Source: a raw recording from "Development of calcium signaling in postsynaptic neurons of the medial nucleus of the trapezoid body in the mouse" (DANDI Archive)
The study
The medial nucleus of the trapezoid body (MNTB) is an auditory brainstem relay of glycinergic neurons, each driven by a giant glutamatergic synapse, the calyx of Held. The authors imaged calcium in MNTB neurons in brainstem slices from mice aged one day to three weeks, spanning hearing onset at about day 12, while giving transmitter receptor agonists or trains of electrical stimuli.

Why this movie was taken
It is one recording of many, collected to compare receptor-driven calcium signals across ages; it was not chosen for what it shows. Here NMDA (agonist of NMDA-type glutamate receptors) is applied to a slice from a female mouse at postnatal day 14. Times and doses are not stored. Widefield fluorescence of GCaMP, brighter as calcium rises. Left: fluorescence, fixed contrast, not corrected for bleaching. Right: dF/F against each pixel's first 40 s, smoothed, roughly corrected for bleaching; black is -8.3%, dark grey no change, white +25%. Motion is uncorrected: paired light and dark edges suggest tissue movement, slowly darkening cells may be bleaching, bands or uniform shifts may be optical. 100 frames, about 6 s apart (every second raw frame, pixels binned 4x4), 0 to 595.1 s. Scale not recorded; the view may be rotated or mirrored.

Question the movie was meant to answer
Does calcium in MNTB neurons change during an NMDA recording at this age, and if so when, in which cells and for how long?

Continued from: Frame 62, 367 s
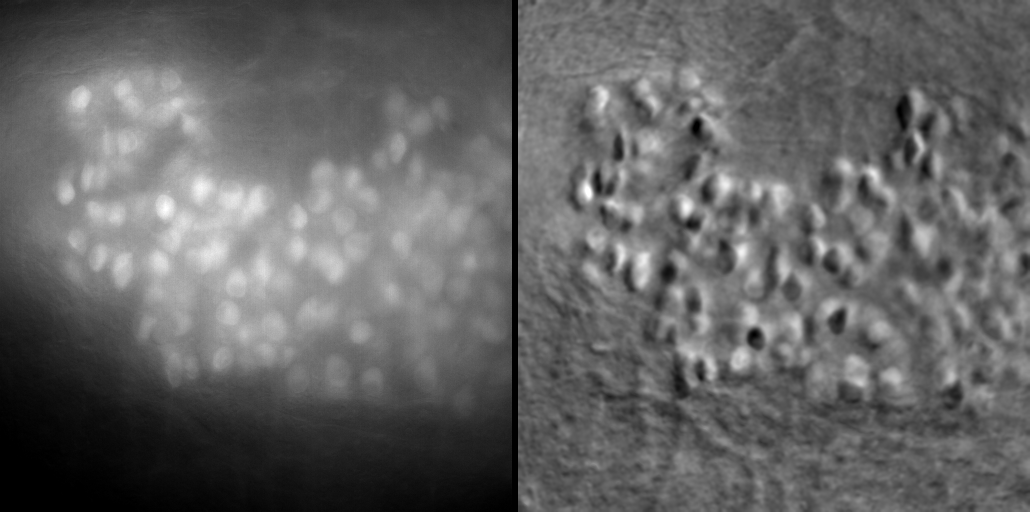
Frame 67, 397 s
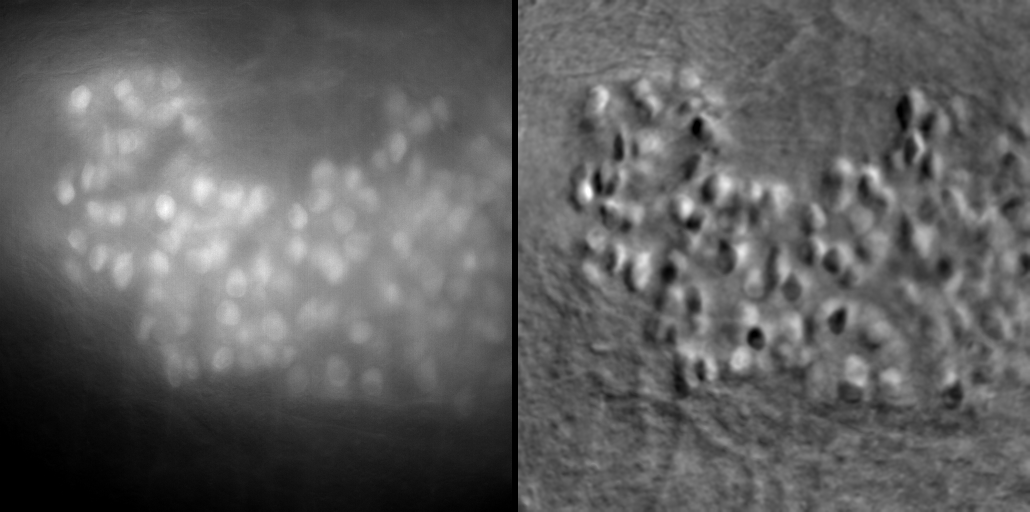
Calcium in the MNTB has now fallen to about half its peak. By 397 s the nucleus averages between 5 and 6% dF/F, some two and a half minutes after the height of the response, and the curled end and the centre have fallen along with the end that responded first. Raw fluorescence is still slightly above its starting level despite several minutes of bleaching, so calcium is probably still raised.

The fading soft-edged soma deeper in the band fits this shared recovery, but its sharpening and dimming neighbours also show a local change of position: the tissue at the early-responding end has shifted relative to the curled end. Single cells there cannot give a clean recovery time; the average across the nucleus is safer.

A half-recovery of minutes is far slower than the usual clearance of a spike-driven load, so it probably follows the drug, or slowly closing receptors, rather than the speed of the pumps themselves.

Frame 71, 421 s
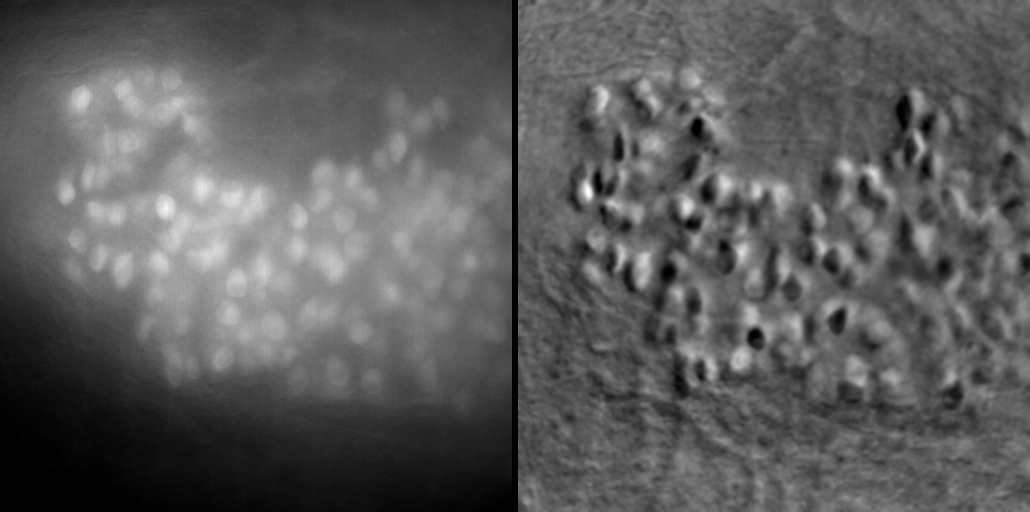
Recovery of calcium in the MNTB picks up pace. Between 397 and 421 s the nucleus drops from between 5 and 6% to just over 4% dF/F, most of it in the last 12 s, a faster fall than in the preceding minutes. Raw fluorescence is now back at its starting level, although without bleaching it would be higher, so a modest calcium elevation probably remains.

The fall is seen at both ends and in the centre, and in tissue between somata and beyond the curled end, where much of the light is scattered from GCaMP-filled neurons. The cells still keep their light and dark sides, because those record displacement rather than calcium.

A quickening decline is what falling NMDA concentration would produce as receptor entry drops away and pumps and mitochondria dominate. That cause is a guess, since no washout time is stored.

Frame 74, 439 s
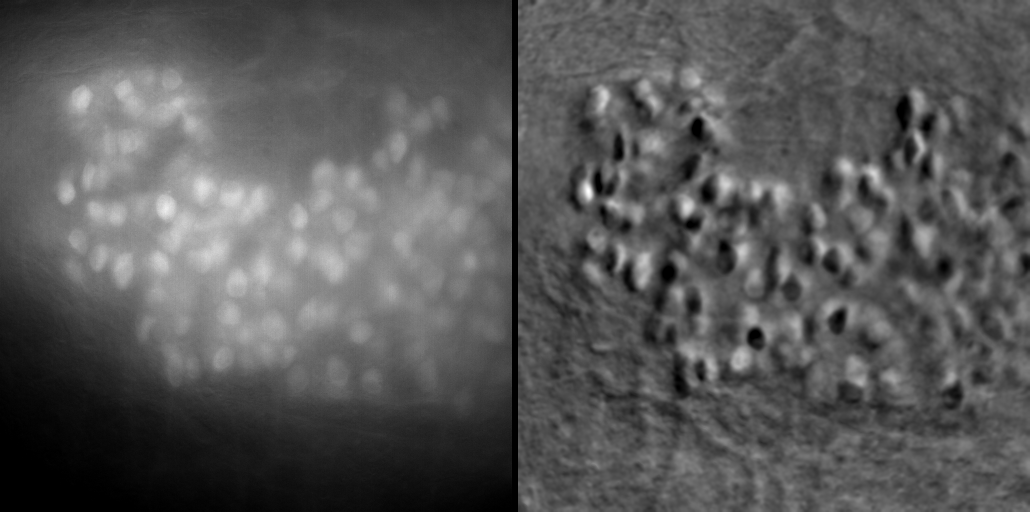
The MNTB neurons keep recovering at the faster pace. Over 18 s the nucleus falls from just over 4 to just over 3% dF/F, about a third of its peak, and raw fluorescence drops below its starting level. Cell bodies and the tissue between them dim together, including the cell-poor tissue at the curled end. In a widefield view that is expected of calcium recovery too: the gaps are lit by dendrites and by out-of-focus somata, so they need not stay constant while the neurons clear their calcium.

Bleaching contributes to the raw fall, but the nucleus lost only about 1.5% per 100 s before the response and is losing several times that now. Most of the loss is therefore probably calcium leaving the cytosol through pumps, exchangers and mitochondrial uptake, with little entry left to oppose it. The tissue still creeps slowly, which blurs single somata without explaining a loss spread over the whole nucleus.

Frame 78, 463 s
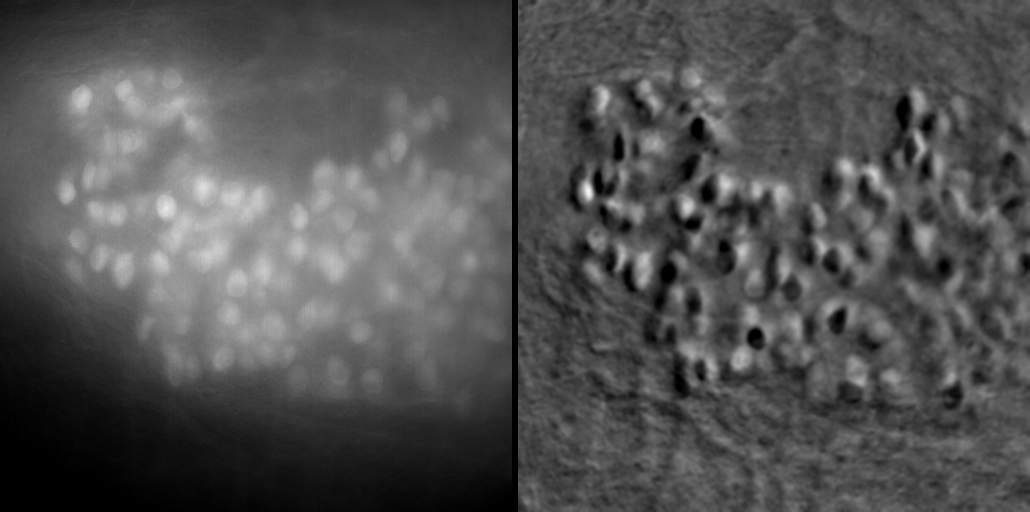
Calcium in the MNTB is now close to its resting level. By 463 s the nucleus averages about 2% dF/F, down from just over 3% at 439 s, and raw fluorescence has fallen well below its starting level, faster than the pre-response fading would take it. Somata, the tissue between them and cell-poor tissue at the curled end all dim together, as expected when a nucleus-wide GCaMP signal, part of it scattered light, fades.

The response has thus lasted close to five minutes, with a rise of about 80 s and a much longer fall. The smooth, common recovery argues against injury, since neurons overwhelmed by calcium would be expected to stay bright. It probably reflects NMDA leaving the tissue or its receptors closing, with extrusion returning calcium toward baseline.

The fixed pattern of light and dark sides is tissue displacement laid over this fall; its steadiness says little about calcium.

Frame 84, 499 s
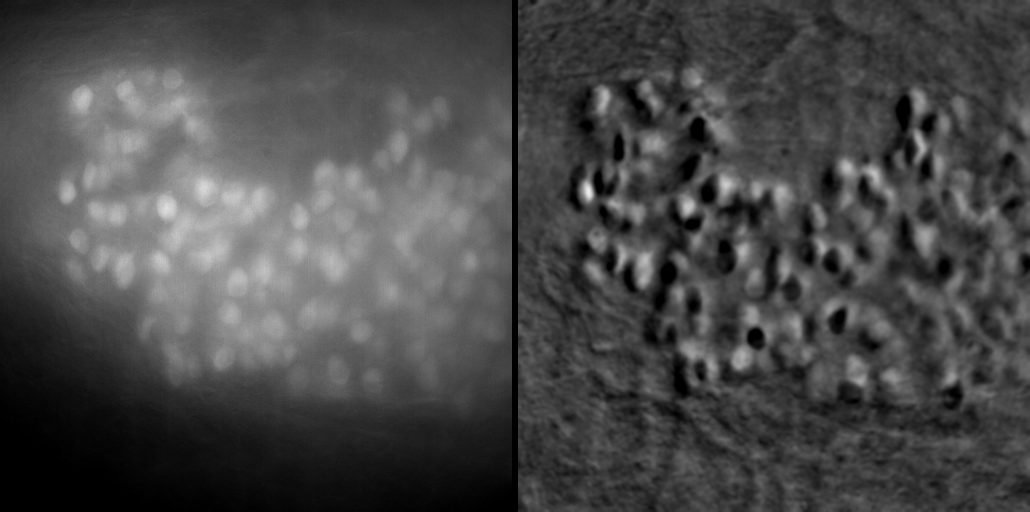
The MNTB neurons have nearly completed their recovery. Over these 36 s the nucleus slips from about 2 to 1% dF/F, and the fall is already slowing, as it would when calcium nears rest. Cells that look light or dark now do so mainly because the tissue has shifted sideways and in depth since the baseline, so neither set can be read as active or silent neurons.

The return is broad: no part of the nucleus keeps a large calcium signal. That fits entry through NMDA receptors having largely ended, through washout or inactivation, with pumps and exchangers having restored the cytosol. The dF/F display is corrected for fading toward its last frames, so the exact level here is less certain than the long fall before it.

Tissue above and below the nucleus darkens between 493 and 499 s, the same outer-row flicker as in earlier frames.

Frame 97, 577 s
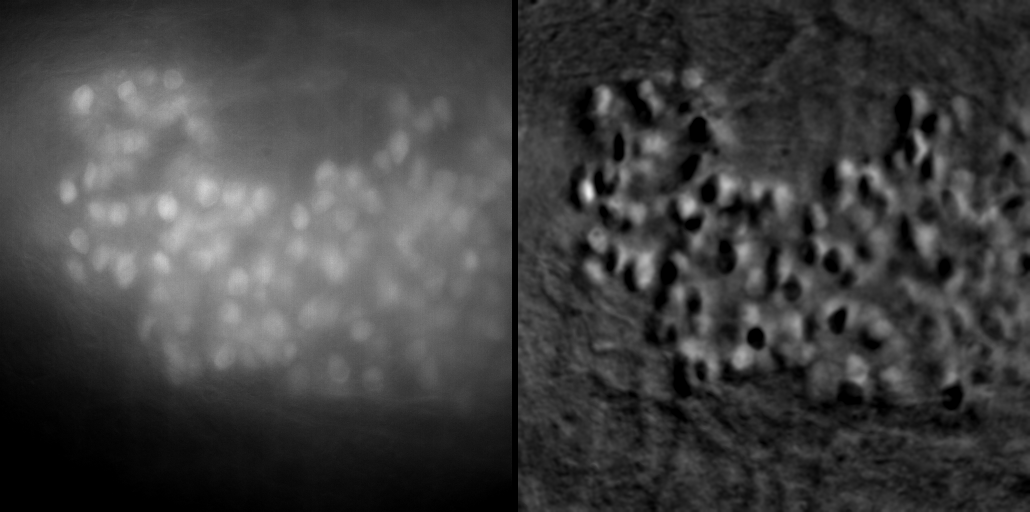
The MNTB's calcium response is over. Through these 78 s the nucleus settles at about its baseline dF/F, after losing the last one percent. The bleaching correction pulls its final frames toward zero, but raw fluorescence gives a similar answer: the nucleus is about 8.5% below its start, near the level to which its slow fading before the response would have brought it. Full or nearly full recovery is therefore probable.

The light and dark somata that remain are mostly the mark of tissue that has moved, by up to about half a cell body, and drifted through focus since the baseline. They do not show calcium still raised in some neurons and lowered in others.

Return to rest implies that the neurons kept enough energy and membrane integrity to pump out a load lasting several minutes. The sharp darkening outside the nucleus at 577 s is outer-row flicker.

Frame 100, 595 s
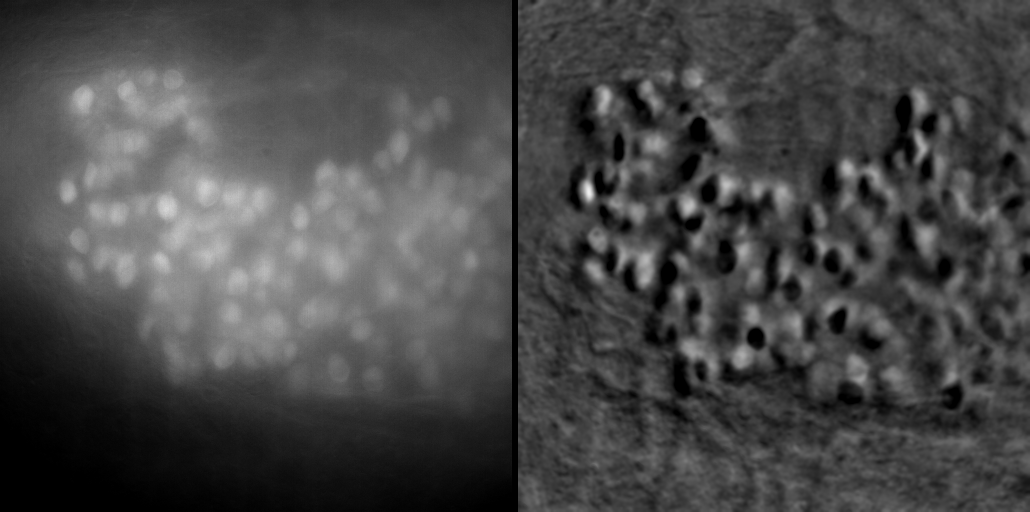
The MNTB neurons end the recording at rest, with calcium back near its starting level. The nucleus holds at about zero dF/F from 577 to 595 s and no second rise begins. Somata still look light or dark against their baseline, but this pattern is the accumulated shift of the tissue in position and focus, not a lasting difference in calcium. Tissue above and below the nucleus recovers its brightness as the outer-row flicker reverses.

The whole response can now be placed: onset near 165 s, a peak near 240 s at about 10% averaged over the nucleus, half-recovery about two and a half minutes later and near-baseline by about 500 s. NMDA receptors, with any voltage-gated channels their depolarization opened, can thus probably still raise calcium in P14 principal neurons. In mice of this age, calcium entry into these neurons is described as occurring mainly through AMPA and NMDA receptors (PMC3289649). Without a stored application time or an antagonist, the link to the drug remains an inference.

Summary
MNTB principal neurons convert excitation from calyces of Held into precisely timed glycinergic inhibition. NMDA receptors can admit calcium into them when depolarization relieves magnesium block, and pumps and mitochondria then clear it. Here the neurons are quiet to about 156 s while the slice drifts slowly. Tissue beyond the upper edge then brightens, and from about 165 s calcium rises in somata and the tissue between them across the whole nucleus. The end that runs out of the field leads, the curled end follows within some 10 s, and the nucleus peaks at about 10% dF/F near 240 s. It falls to half by about 397 s, faster after about 410 s, and is near baseline by about 500 s.

Raw fluorescence shows the same rise and fall. It ends below its start, near where pre-response fading alone would have brought it, so recovery is not just a product of the bleaching correction. Somata brighten more than their surroundings during the rise, which a uniform light change would not do. Two things hide the response: outer rows of the image flicker together, and tissue shift plus defocus paint light and dark sides on cells. Neither reflects calcium.

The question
Yes, calcium probably does change. It rises from about 165 s, peaks near 240 s and returns toward baseline by about 500 s (compare 156, 198, 240, 397 and 499 s). It is shared: each of 87 somata that could be followed was brighter near 234 s than near 150 s, typically by about 9% in raw fluorescence, although blurred light from neighbours adds to each. Single-cell durations are not reliable once focus has shifted. NMDA is the likely cause: two other P14 and two P7 NMDA recordings of this dataset rise in a similar window. A slice labelled DHPG, with that label uncertain, also rises modestly then, and none of these is a vehicle or antagonist control, so drug specificity is not proven. P14 neurons thus appear to keep an NMDA-driven calcium route; size cannot be compared across ages from these clips.

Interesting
1. The response sweeps along the nucleus: half-rise comes near 194 s at the leading end, 202 s in the centre and 205 s at the curled end. The drug front is the simplest cause, but receptor supply could vary along the tonotopic axis. I am confident of the order, not of its cause. Reversing bath flow on a slice of known orientation would test it.

2. Tissue beyond the upper edge, most clearly near the leading end, responds before the nucleus, peaks near 174 s and fades within about a minute, while the neurons stay raised for minutes. It may be neuropil or another cell type with faster clearance or desensitization, though scattered light from unseen cells is possible. Confidence in the timing is fair and in the source low. Cell-type markers and confocal imaging would test it.

3. The ring-shaped soma fills in before the main rise, by 168 s, so focus drift is the likelier reason, not GCaMP entering a stressed nucleus. It then brightens by about 8% at its centre in one 6 s step, much faster than the nucleus as a whole. An abrupt start could mean a depolarization threshold that relieves magnesium block. Confidence is low from one cell. Faster imaging, with and without magnesium or sodium-channel block, would test it.

